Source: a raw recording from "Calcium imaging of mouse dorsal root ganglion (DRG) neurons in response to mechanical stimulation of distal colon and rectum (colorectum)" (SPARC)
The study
The authors image whole DRGs, still connected to the colorectum ex vivo, to characterise how colorectal sensory neurons respond to mechanical and chemical stimuli and where those neurons lie in thoracolumbar and lumbosacral ganglia.

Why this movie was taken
It is one of many recordings across mice, ganglia and stimuli, not chosen for what it shows. T13 ganglion, female mouse, 19.7 weeks, zymosan group (not explained in the record). VGLUT2 sensory neurons express GCaMP6f (brighter when calcium rises); only a small share of a ganglion's neurons serve the colon. The stimulus, read from the file name, is probably graded colorectal distension (steps from 15 to 60 mmHg); onset times are not recorded. Top: widefield fluorescence, reduced in size. Bottom: the same field, aligned, showing each spot's rise over baseline relative to its surroundings (black none, white 4%), lightly smoothed. It hides field-wide changes; focus shifts, movement or debris can light it up, and rings or crescents during shifts are probably dust. 175 frames, one in 12 kept, about 0.2 s apart, over about 35 s (timing estimated from this mouse's other recordings); brief events can be missed. Scale not recorded.

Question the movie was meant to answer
Do any neurons in this ganglion change their calcium signal during the recording, and if so where and when?

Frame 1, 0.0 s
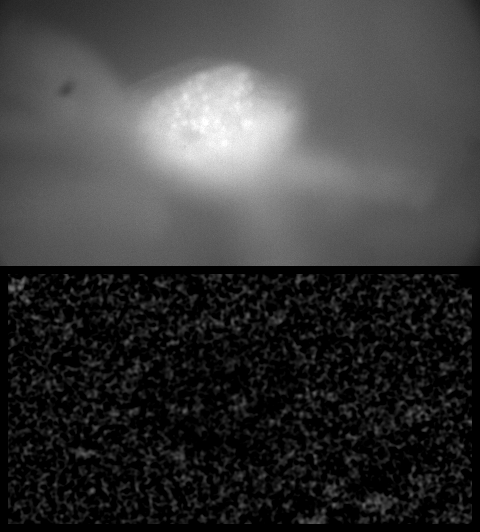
The ganglion holds the cell bodies of pseudounipolar sensory neurons, each with one axon that splits, one branch running out to the body and the other to the spinal cord. At T13, the few neurons that serve the colorectum are known to reach it through the splanchnic nerves. Stretching the gut wall opens mechanically gated channels in their endings. If spikes result and invade the soma, voltage-gated calcium channels open, and GCaMP6f brightens within a fraction of a second, then fades more slowly as calcium is cleared. Graded distension, if that is the stimulus here, would test which neurons respond and at what pressure. Zymosan, in other work, inflames or sensitises colorectal afferents, but its role here is unstated.

At this moment the neurons appear to be at rest. GCaMP6f outlines a cluster of rounded somata near one edge of the ganglion, while the rest glows diffusely, probably from cells out of focus, and a dim tapering strand leaving it is probably nerve or root. Bright somata need not be active, since expression level, resting calcium and depth all set brightness. The rise-over-baseline view shows only fine speckle inside and outside the ganglion, with no soma-sized signal standing out.

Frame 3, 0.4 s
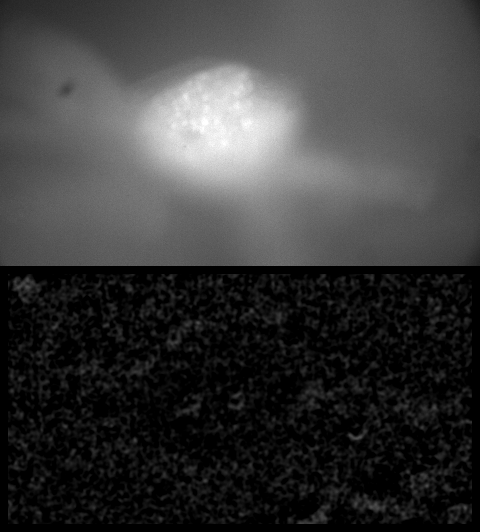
The neurons still appear to be at rest: no soma has brightened over these 0.4 s in a way that looks like spike-driven calcium entry. The GCaMP6f-bright somata keep nearly the same pattern, and the ganglion holds still. The rise-over-baseline view shows faint partial rings and patches inside the ganglion. They are probably there from the first frame, where heavier speckle hides them, and they change little by 0.4 s. A calcium rise that fills a cell body should give a compact, filled spot over that soma. These partial outlines lie along edges, and a similar crescent appears outside the soma cluster, over the nerve-like strand, so dust in the optical path is the likelier cause.

Silence this early fits a quiet baseline before any stimulus, but onset is unknown. It would also fit a stimulus too weak to recruit colorectal neurons here, or responding cells too deep to resolve.

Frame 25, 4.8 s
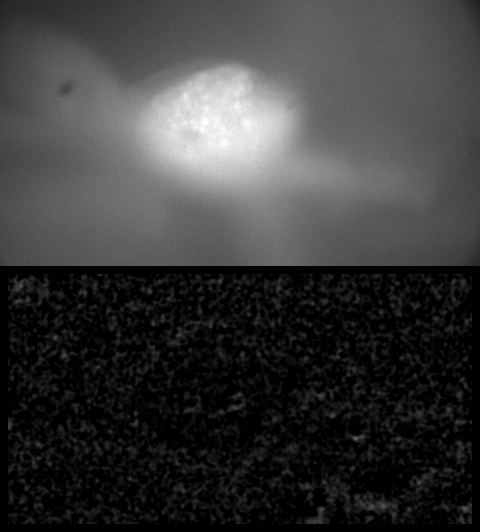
The neurons stay quiet through 4.8 s: no soma in the ganglion shows a filled calcium rise that climbs and then decays. The GCaMP6f-bright somata keep their pattern. The faint arcs among them and over the nerve-like strand waver in place without growing into cell-sized spots, which strengthens the earlier reading of slight shift or dust rather than calcium entry.

Nearly five seconds of silence says that no resolvable neuron is firing strongly enough to load its soma with calcium. That is expected of DRG neurons without input, since other work finds most have little spontaneous activity. A burst would probably leave a calcium transient long enough to be sampled here, but one or two spikes could be lost in the speckle. If distension has already begun, it has not visibly recruited any cell in focus. A pre-stimulus baseline remains just as possible.

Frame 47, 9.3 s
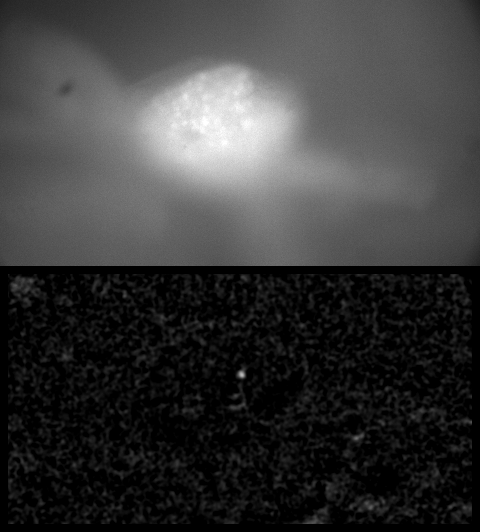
One neuron in the soma cluster has probably begun to fire, the first convincing calcium rise here. A compact, filled, soma-sized spot appears beside one of the GCaMP6f-bright somata near the cluster's edge, so the active cell is probably a dimmer neighbour. It is just detectable at 7.2–7.8 s, jumps at 8.0 s, dips slightly at 8.4 s and peaks near 9.1 s at 3–4% over its surroundings. The ganglion holds still throughout and no neighbouring soma changes with it, so a tissue shift cannot explain the spot.

In DRG somata, single action potentials usually raise GCaMP6f by more than 3%, and the signal takes 1–2 s to return to baseline (PMC6513768). Two crests about 1 s apart therefore suggest a few spikes or short groups of them, each adding calcium before pumps clear the last load, with out-of-focus glow probably diluting the rise.

A colorectal afferent crossing its pressure threshold could behave this way, but no movement yet suggests that the gut is being stretched. Spontaneous firing or input from another target is just as possible.

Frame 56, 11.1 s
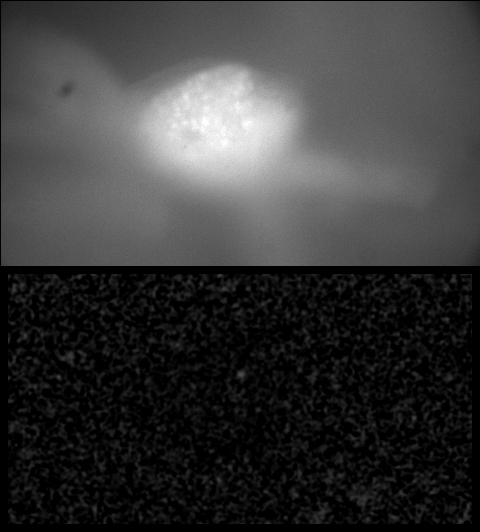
The neuron near the cluster's edge has probably stopped firing strongly, and its soma is clearing calcium. Its signal falls to about a third of its peak by 9.9 s, rises again to about 2% at 10.5–10.7 s, and is halved by 11.1 s. When spikes slow, voltage-gated channels close, and pumps and buffers lower free calcium. In other work GCaMP6f in DRG somata returns to baseline within 1–2 s (PMC6513768), so this fall fits a short episode of spiking rather than sustained discharge. The recovery is probably a second, smaller group of spikes.

The ganglion begins to move at about 10.6 s, the first displacement of the recording. The arcs among the somata disappear with it while the spot persists, which suggests the arcs belong to fixed dust and the spot to a cell. The second rise is already visible at 10.5 s, at or just before the movement, so whether a pull on the tissue triggered it cannot be told. The first, larger episode clearly came before any movement.

No other soma joins. Spontaneous firing now explains the first episode better than stretch.

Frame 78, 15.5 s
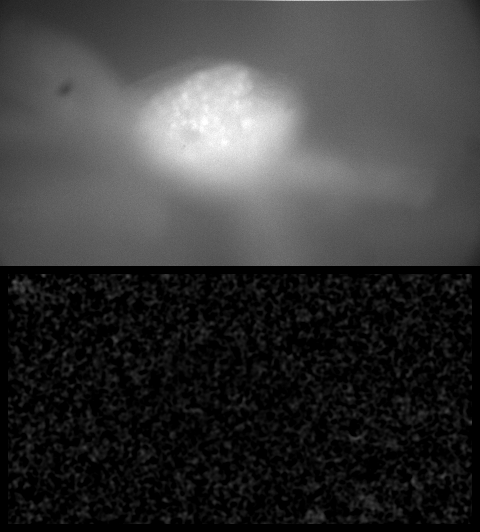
The same neuron near the cluster's edge has probably fired another short burst and then fallen quiet, while the ganglion is held in a displaced position. Its soma is close to baseline by 11.5–11.9 s, shows about 1% at 12.3–12.9 s, brightens as a compact spot to 1.5–2% at 13.3–13.7 s, and is back in the speckle by 14.7 s. A return at the same place, with no arcs around it at 13.3 s, favours renewed calcium entry over noise.

The displacement that began near 10.6 s lasts until about 15.3 s, when the tissue moves back. It starts and ends sharply, as a pressure step pulling on the gut and nerve might, though bath or stage motion remains possible. If the gut was stretched for these nearly 5 s, this cell did not fire in proportion. Its episodes get smaller and its calcium reaches baseline while the pull is still on. That weakens the slowly adapting reading and favours irregular spontaneous firing.

No other soma joins. The patch at 14.7 s lies outside the ganglion beside a dark speck, so it is probably debris.

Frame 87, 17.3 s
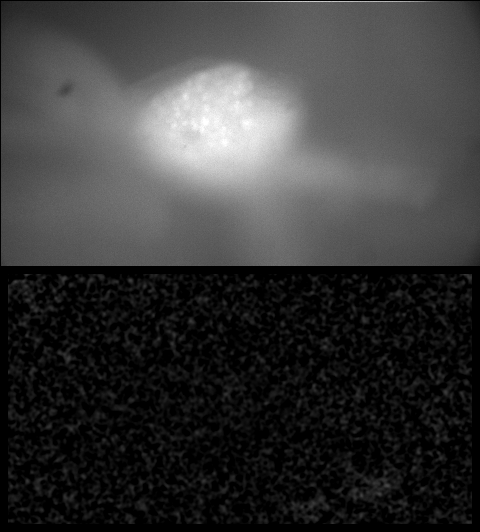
The neurons are quiet again: from 15.5 to 17.3 s no soma shows a convincing filled calcium rise. The cell near the cluster's edge shows at most a faint, slightly elongated trace at 15.9–16.1 s, of about 1%, just after the ganglion has moved back. One spike could leave so small a signal, but so could an imperfectly corrected shift. Its clear episodes have not continued as a regular rhythm, and pumps have probably returned its calcium close to rest.

The crescent over the nerve-like strand is back while the ganglion lies near its original position, and it vanishes by 17.3 s. The ganglion is displaced again at about 17.0 s, roughly 6.4 s after the first displacement began. That ties the crescent to tissue position, so it is dust rather than axonal calcium. A second sharp movement at this interval begins to look like a repeated pull on the preparation. The edge cell does not light up as it starts, so this movement alone does not create its signal.

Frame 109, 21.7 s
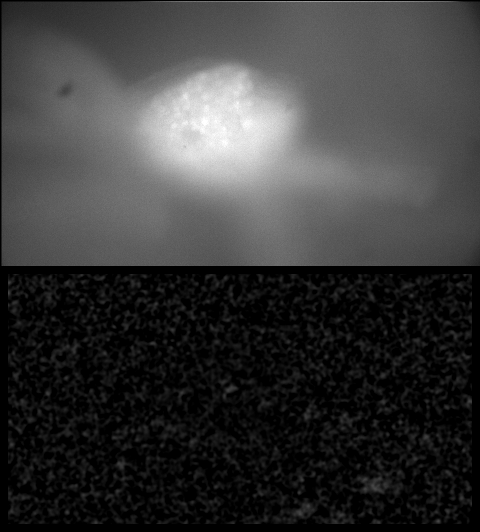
The neurons remain quiet through a second held displacement of the ganglion, from 17.3 to 21.7 s: no soma shows a filled calcium rise that climbs and decays. The cell near the cluster's edge shows no new episode, about 8 s after its last clear one, so any firing is probably too sparse to raise its calcium visibly. If the movement is a pressure step pulling on the gut and nerve, that step recruited no resolvable neuron. This fits few or no colorectal cells in focus, but the movement alone does not prove that pressure rose.

A faint curved mark returns among the somata by 18.1 s and wavers there through 21.7 s without filling a cell body. Diffuse patches beyond the nerve-like strand stay raised over the same stretch, in tissue without ganglion somata, so both follow the tissue's position rather than calcium. The somata stay as sharp as before, so loss of focus is unlikely to be hiding a response of several percent, though one below about 1% would be missed.

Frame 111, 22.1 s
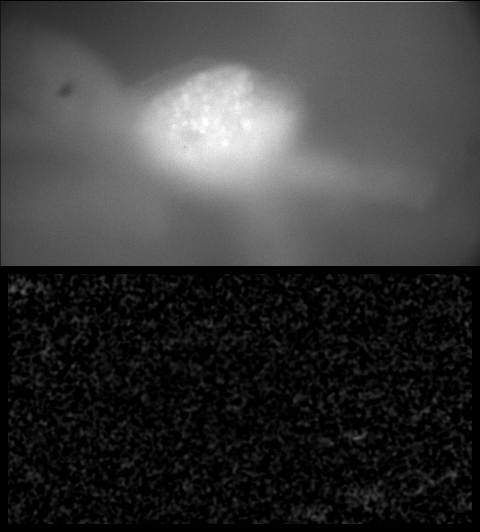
The neurons stay quiet as the ganglion moves back toward its original position between 21.7 and 22.1 s, ending a displacement of nearly 5 s. No soma shows a filled calcium rise on release, and the cell near the cluster's edge shows no new episode. The small mark among the somata at 21.7 s is back in the speckle by 21.9 s, and only a faint curve lies nearby at 22.1 s. A soma loaded with calcium by a burst would probably stay bright longer than that, because clearance and GCaMP6f's own release of calcium are slow, so this is no sign of firing.

The crescent over the nerve-like strand returns at 21.9 s and sharpens at 22.1 s, while the patches beyond the strand fade. Spikes cross this length of nerve within milliseconds, so axonal calcium entry should light a stretch of the strand rather than one fixed curved edge. The crescent belongs to the tissue's resting position, which supports dust.

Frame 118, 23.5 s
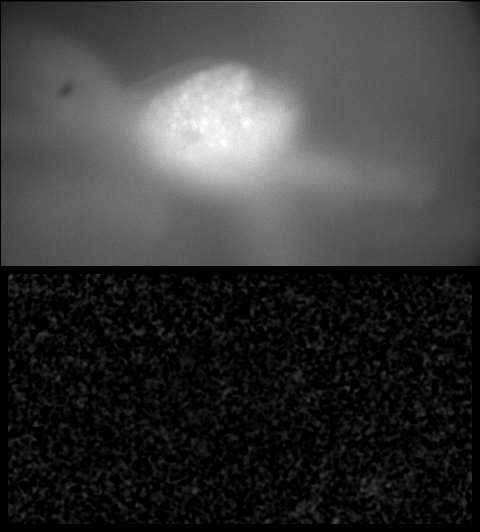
The neurons are still quiet: from 22.1 to 23.5 s no soma shows a filled calcium rise, and the cell near the cluster's edge stays in the speckle, now about 10 s after its last clear episode. The ganglion rests near its original position for a little over a second, so this is a pause between displacements, and no rebound firing follows the last one. The cell could still fire an occasional spike, but it is not bursting strongly enough to show in the sampled frames.

If the displacements mark pressure steps, this neuron is not following them with growing activity: it was most active before the first and silent during the second. That makes spontaneous firing or a brief, separate input more likely than graded coding of distension.

The crescent over the nerve-like strand holds its shape until about 23.1 s, then is lost by 23.5 s as the tissue starts to move again. It never spreads along the strand, so it still reads as dust rather than axonal calcium.

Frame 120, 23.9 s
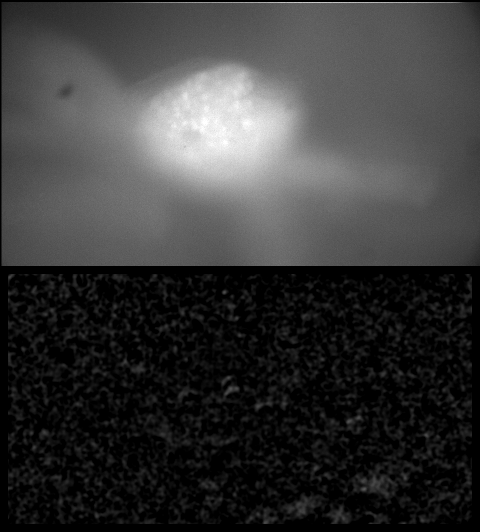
The neurons show no convincing new firing as the ganglion is displaced a third time, from 23.5 s, about 6.5 s after the second displacement began. Faint paired arcs return among the somata at 23.7 s and strengthen slightly at 23.9 s, but they trace edges rather than filling a cell body. Diffuse patches beyond the nerve-like strand brighten at the same time, in tissue without ganglion somata, so one mechanical cause explains both better than calcium entry. The somata stay sharp, so this is mainly a sideways move rather than a loss of focus.

Three sharp displacements at a nearly constant interval are hard to explain by drift. A controlled pressure step pulling on the gut and nerve would do it, and a rhythmic contraction could too. Other work on this kind of preparation steps the pressure through 15, 30, 45 and 60 mmHg for 5 s each (PMC6513768). No resolvable neuron has responded within the first 0.4 s.

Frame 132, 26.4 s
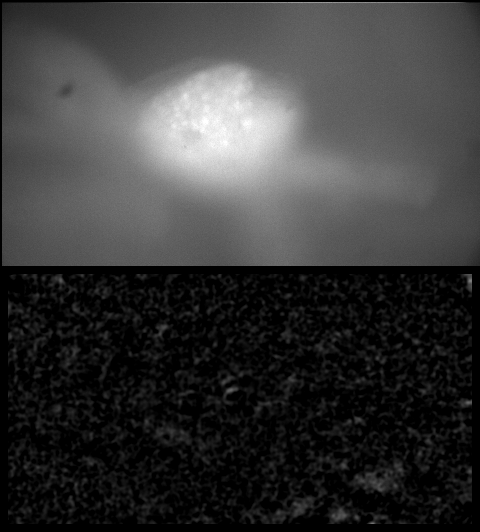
The neurons show no convincing new firing from 23.9 to 26.4 s, and the cell near the cluster's edge stays in the speckle, nearly 13 s after its last clear episode. The paired arcs among the somata persist throughout without filling a cell body. Sustained firing could hold calcium high for that long, but it should fill the soma rather than trace its edges, so the tissue has more likely settled in a slightly displaced position.

A faint haze along the ganglion's lower margin, below the focused somata, becomes a little clearer by 25.9–26.4 s. Deep neurons loading calcium could look this blurred. However, similar haze persists beyond the nerve-like strand, where there are no ganglion somata, so a slow focus or tissue shift is likelier.

If the gut is being held distended, no neuron in focus shows the maintained discharge expected of a slowly adapting afferent, though a weak or deep responder could be missed.

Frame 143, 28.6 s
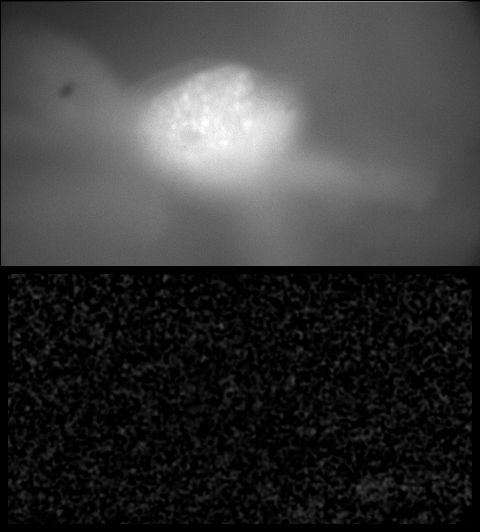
The neurons show no convincing firing from 26.4 to 28.6 s, and the cell near the cluster's edge stays in the speckle, about 15 s after its last clear episode. The paired arcs among the somata persist to 28.2 s, then sink almost completely into the speckle by 28.6 s. The haze along the ganglion's lower margin goes with them, and the patches beyond the nerve-like strand fade sharply too.

Such a joint loss within about 0.4 s, in tissue with and without somata, shows the preparation moving back toward its baseline position. Deep neurons clearing calcium would probably fade more gradually, with no matching change outside the ganglion, so the deep-responder reading of the haze is weakened. The brief patch at 27.8 s lies outside the ganglion at the dark speck, so it is probably debris.

This third displacement lasted about 5 s, like the two before it, and was larger. Equal durations with growing size fit stepped distension better than drift or irregular contractions, though no pressure record confirms it. No resolvable neuron visibly answered the step or its release.

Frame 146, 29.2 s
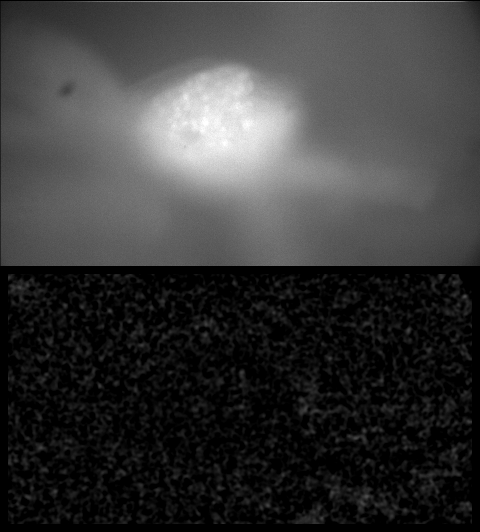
The neurons stay quiet from 28.6 to 29.2 s: no soma shows a filled calcium rise, and the cell near the cluster's edge remains in the speckle, nearly 16 s after its last clear episode. No delayed calcium rise has followed the end of the displacement so far, so if that movement was a pull from the gut, neither it nor its release visibly recruited a resolvable neuron.

The ganglion still appears to be moving slightly. A faint streak along its margin facing the dark speck at 28.8–29.0 s is gone by 29.2 s, when a diffuse patch appears at the opposite margin, where the nerve-like strand leaves. Margins lighting in turn fit a small sideways shift better than calcium entry. Axonal calcium entry at that exit is unlikely, because the weak marks along the strand stay in separate pieces. A rise of a percent or so in a deep cell could still be missed.

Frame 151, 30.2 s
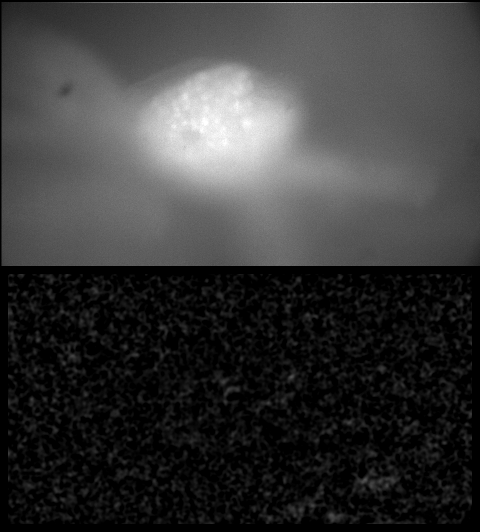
The neurons remain quiet from 29.2 to 30.2 s: no soma shows a filled calcium rise, and the cell near the cluster's edge stays in the speckle, about 17 s after its last clear episode. The diffuse patch where the nerve-like strand leaves the ganglion fades by 29.8 s without spreading along the strand or into any soma, which supports reading it as shift rather than axonal calcium entry.

At 30.0 s the ganglion is almost featureless, as expected of neurons at resting calcium in tissue lying close to its baseline position. By 30.2 s a faint curve returns among the somata, with a weak mark at the ganglion's margin, as the preparation shifts slightly again. Neither fills a cell body, so renewed motion is likelier than firing. The brief patch at 29.4 s is again at the dark speck, so probably debris.

More than 1.5 s after the displacement ended, no delayed response is visible, though a weak or deep one could be missed.

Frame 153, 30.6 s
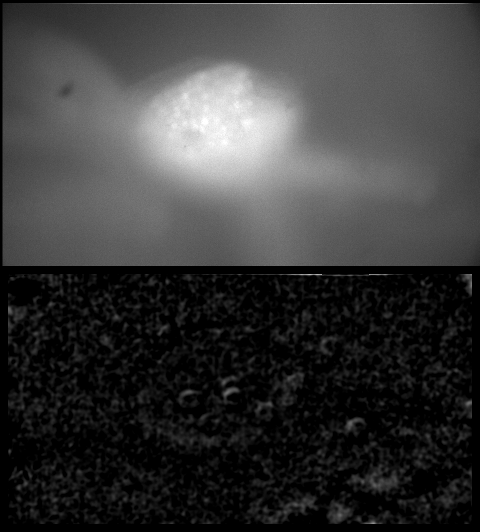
The neurons show no convincing firing from 30.2 to 30.6 s; instead the ganglion is being displaced a fourth time. Arcs among the somata sharpen over these 0.4 s, and matching crescents appear over the nerve-like strand and in the area beyond the ganglion where there are no somata. Calcium entering neurons could not draw the same curved edge in all these places, so dust fixed in the optical path, exposed as the tissue moves, is the best explanation. The GCaMP6f-bright somata soften very slightly, so a small focus change may accompany the move.

The haze along the ganglion's lower margin returns together with the patches beyond the strand, as in the earlier displacements, which further weakens the deep-responder reading. The onset comes about 6.6 s after the third, keeping the regular interval, so a timed pressure step pulling on the gut and nerve is now the likeliest cause. The cell near the cluster's edge shows no clear spot, although the nearby arcs could hide a small rise.

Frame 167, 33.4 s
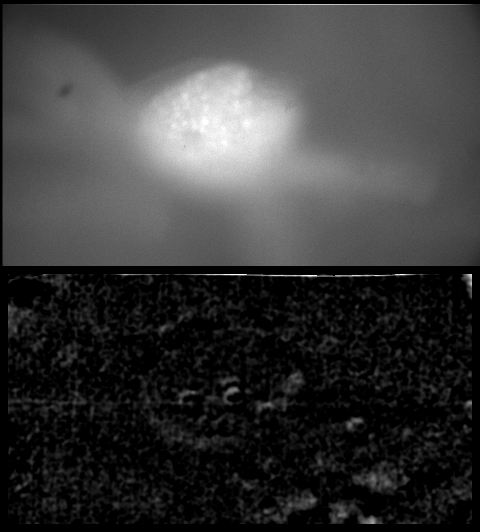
The neurons show no convincing firing from 30.6 to 33.4 s; the ganglion has stayed in its displaced position for about 3 s, the farthest it has moved so far. The paired arcs among the somata, the haze along the lower margin and the patches beyond the nerve-like strand persist together and more strongly than in the earlier displacements, which supports a shared mechanical cause rather than calcium entry.

An elongated patch on the ganglion's margin near the strand is clearer at 33.0–33.4 s. A group of marginal neurons loading calcium could look like this, but the patch wavers, follows the ganglion's steep bright edge and has no soma outline, so displacement is likelier. The crescent over the strand becomes more compact by 32.4 s without spreading along it, so axonal calcium entry remains unlikely.

The cell near the cluster's edge shows no clear new episode, about 20 s after its last; a faint mark there near 30.8 s lies close to the arcs and cannot be separated from the movement. If this is the strongest stretch of the series, no resolvable neuron shows maintained discharge, though weak or deep responders could be missed.

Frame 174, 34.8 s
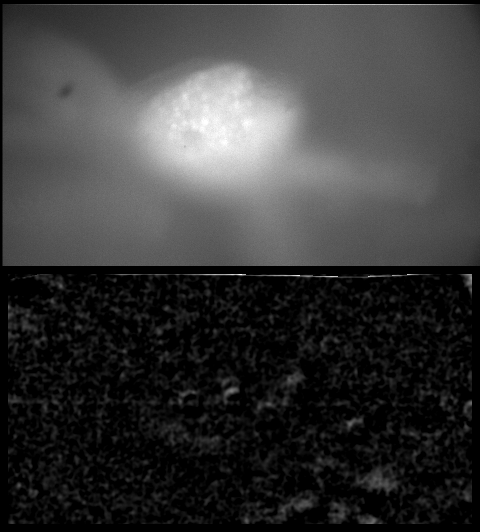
The neurons show no convincing firing from 33.4 to 34.8 s, and the ganglion is probably starting to return from its fourth displacement. The arcs among the somata, the lower-margin haze and the patches beyond the nerve-like strand hold through 34.6 s, then dim together at 34.8 s. The elongated marginal patch stays up until the same moment, which supports displacement over marginal neurons clearing calcium. This decline begins nearly 5 s after onset, like the earlier displacements. Four displacements of nearly equal length at nearly equal intervals, each larger than the last, match a four-step graded distension far better than bath or stage motion. The patch at 34.2–34.4 s lies at the dark speck, so it is probably debris.

The cell near the cluster's edge remains in the speckle, about 21 s after its last clear episode. Near the recording's end, it is still the only probable responder, active in episodes between about 7 and 14 s. It was most active before the first displacement and silent through the larger later ones, so distension is an unlikely driver. Weak or deep responders remain possible.

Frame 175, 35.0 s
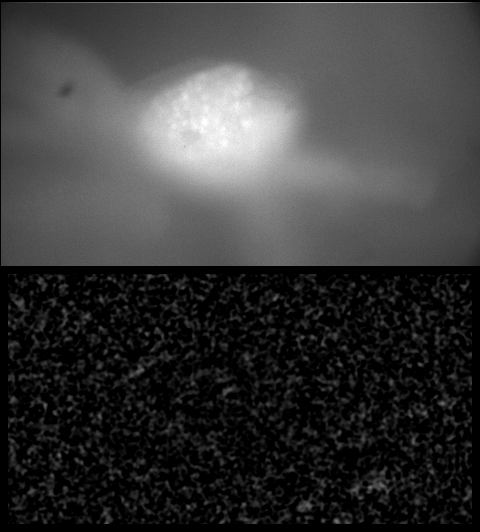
The neurons end the recording quiet, as the ganglion returns from its fourth displacement. Within about 0.2 s the arcs among the somata shrink to a faint trace, the lower-margin haze and elongated marginal patch sink into the speckle, and the patches beyond the nerve-like strand fade. Neurons clearing a calcium load through pumps and buffers would probably dim more gradually, and tissue without somata would not dim with them, so this further weakens the marginal-neuron reading. A weak streak on the margin facing the dark speck resembles the one after the third return, which fits a similar movement back, though it barely exceeds the speckle.

No soma shows a filled calcium rise on release. The cell near the cluster's edge, without a clear episode for nearly 22 s, remains the only probable responder. Its largest episode came before any displacement, and its last clear one fell within the first and smallest. If the displacements mark rising pressure, this cell does not encode it, and spontaneous firing or an unrelated input fits better.

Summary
A DRG neuron's peripheral ending turns gut stretch into spikes. When spikes invade the soma, calcium enters through voltage-gated channels and GCaMP6f brightens, until pumps and buffers clear the load. In this T13 ganglion, no resolvable neuron showed a calcium rise until about 7.2 s. One soma near the cluster's edge, beside a brighter one, then rose to 3–4% at about 9.1 s, fell to about 1% by 9.9 s, recovered to about 2% at 10.5–10.7 s and was near baseline by 11.9 s. It rose again, to 1.5–2%, at 13.3–13.7 s and was in the speckle by 14.7 s. This was probably intermittent spiking. No other soma joined, and the cell showed no clear later episode. The ganglion was still until about 10.6 s, then was displaced four times: about 10.6–15.3, 17.0–21.9, 23.5–28.5 and 30.1–35.0 s, each time farther. Arcs and haze followed its position in tissue with and without somata, so they come from motion and dust rather than calcium.

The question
The movie answers this partly. One neuron near the edge of the soma cluster probably changed its calcium, at about 7.2–11 s and 12.3–14 s. The best evidence is the filled, soma-sized spot at 8.0–9.5 s, while the ganglion held still, and its return at 13.3 s without surrounding arcs. No other focused neuron responded convincingly, though rises below about 1%, deep cells and very brief events could be missed. Distension is an unlikely driver. The four displacements last nearly 5 s and recur about every 6.5 s, and they match the four 5-s pressure steps used in this kind of preparation (PMC6513768). The same cadence appears in another distension recording of this ganglion and not in its two shear recordings. If they mark the steps, the cell's largest episode began about 3.5 s before the first, and it showed no clear response to the later, larger ones. Pressure itself was not recorded.

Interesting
The probable responder seems to fire without distension. In a shear recording of the same focal layer, a weaker spot appears at the same soma at about 22–23 s, with no stepped displacement. This could be spontaneous firing, perhaps sensitised by zymosan, though flow or another body target could drive it. Confidence is moderate that the cell is active and low on the cause. Long unstimulated recordings, with and without cutting the splanchnic nerve, in zymosan and control ganglia would test this.

Neighbouring somata did not brighten with it. Other work finds that colonic inflammation increases gap-junction coupling among the satellite glia around DRG neurons (PMC4602093), and no spread to neighbouring neurons was visible here. Confidence is low, since one weakly active cell is a poor test. Stimulating single neurons, with and without gap-junction blockers, would be better.

The tissue itself may report the stimulus. Displacements that grow from step to step suggest the distended gut pulls on the nerve and ganglion, so movement could time the steps when pressure was not logged. Confidence is moderate to high for a timed mechanical stimulus and lower for its exact onset. Synchronised pressure records would settle it. If it holds, no neuron in focus at this layer of T13 visibly encoded graded distension, which fits the small share of its neurons that serve the colon.

